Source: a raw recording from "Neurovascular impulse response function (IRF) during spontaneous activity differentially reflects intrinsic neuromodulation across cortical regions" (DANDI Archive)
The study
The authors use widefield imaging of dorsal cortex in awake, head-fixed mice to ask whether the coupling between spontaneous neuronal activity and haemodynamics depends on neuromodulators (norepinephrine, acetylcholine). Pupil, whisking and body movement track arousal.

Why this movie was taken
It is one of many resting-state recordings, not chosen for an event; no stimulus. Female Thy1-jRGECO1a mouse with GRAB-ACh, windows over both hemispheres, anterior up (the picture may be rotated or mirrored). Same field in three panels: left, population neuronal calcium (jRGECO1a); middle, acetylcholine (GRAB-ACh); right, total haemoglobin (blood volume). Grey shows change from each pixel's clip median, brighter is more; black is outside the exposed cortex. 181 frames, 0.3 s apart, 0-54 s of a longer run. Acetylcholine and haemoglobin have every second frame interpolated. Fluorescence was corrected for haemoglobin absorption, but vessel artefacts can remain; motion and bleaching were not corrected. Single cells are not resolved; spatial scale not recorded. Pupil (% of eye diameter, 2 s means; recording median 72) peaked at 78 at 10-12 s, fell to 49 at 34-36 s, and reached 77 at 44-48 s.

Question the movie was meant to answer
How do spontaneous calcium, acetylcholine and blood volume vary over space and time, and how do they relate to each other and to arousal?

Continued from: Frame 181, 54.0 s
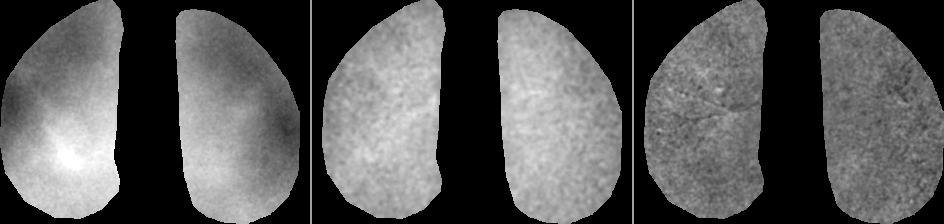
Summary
Dorsal cortex generates structured activity without a stimulus. Pyramidal populations repeatedly pass activity among lateral, anterolateral and posteromedial areas within fractions of a second, usually in both hemispheres together, probably through shared thalamic and callosal drive with local recurrent excitation. Intense regional bursts beside silent neighbours are common around 25–35 s, while the pupil is small, but large swings and widespread silence also occur near and after the 44–48 s pupil peak. Posteromedial bursts beside quieter lateral cortex often coincide with acetylcholine rises (5.7, 7.5, 15.6, 19.2, 54.0 s), though not at 25.5 s.

Acetylcholine varies more slowly and nearly uniformly, as expected of diffuse basal forebrain release, and is higher when the mouse whisks or moves. Its longest surges, around 7.8–10.5 and 39.6 s, come as the pupil widens; it is lowest at 34.8 s, near the pupil minimum, but below usual at the second pupil peak.

Blood volume combines local tissue rises, about one to two seconds after some calcium bursts (8.4–10.2, 12.6, 29.4–31.8, 38.4 and 50.4 s), with wider swings in medial vessels (7.8, 23.4, 36.6 s) that do not copy the calcium map. Several wide surges fall in periods of raised whisking or body movement.

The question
The movie answers this partly. It clearly separates the signals' patterns: calcium is regional and fast, acetylcholine broad and slower, and blood volume a mixture of tissue and vessel changes (7.8, 25.8, 54.0 s). Calcium sometimes rises with acetylcholine (7.8, 54.0 s), but strong lateral bursts also occur when acetylcholine is low (12.0, 21.3 s). Local neurovascular coupling is best supported at 29.4–31.8 s, yet several bursts lack a clear response. Acetylcholine and blood volume often move together, but shared vessel lines at 33.3 s show possible haemoglobin residue. Over two-second means, acetylcholine follows whisking and body movement (correlation about 0.5), as it does more strongly in another mouse; blood volume does so more weakly. Another recording of this mouse, almost without movement, has equally wide blood-volume swings, so movement is not required for them. Two pupil cycles fit acetylcholine leading the pupil, as in other work (PMC5105162), but cannot establish it, or show that neuromodulators change coupling.

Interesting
1. Right far-lateral populations burst at 26.4 s, then fall silent as a left focus peaks at 27.0 s, somewhat behind the mirror position. This could be local excitation and down-state-like silence in different areas, or slow spread between hemispheres. The mismatch is clear, but its mechanism is uncertain, and 0.3 s sampling may hide faster exchanges. Faster imaging with paired electrophysiology and callosal silencing could test it.

2. Medial vessels flip between low and high blood volume away from the strongest calcium (7.8, 36.6 s), once for about half a second (41.4 s). They stay low during sustained movement at 8–11 s, as midline draining veins do early in locomotion (PMC11931294), but also at 46.2–49.2 s with little movement. This could be venous filling or neuromodulatory vascular control. I am confident of the dissociation, not its cause. Two-photon measurements of arterial and venous diameter, with motion tracking and adrenergic blockade, could separate these.

3. GRAB-ACh, usually uniform, forms patches over calcium foci (8.4–9.6, 26.4, 28.8–32.4, 38.4–39.6 s). The 26.4 s patch follows calcium without blood volume, while later phases of the others follow blood volume. Locally regulated release is possible, but crosstalk plus haemoglobin residue could produce both, so confidence is low. A ligand-insensitive GRAB-ACh control and imaging of cholinergic axons could test it.

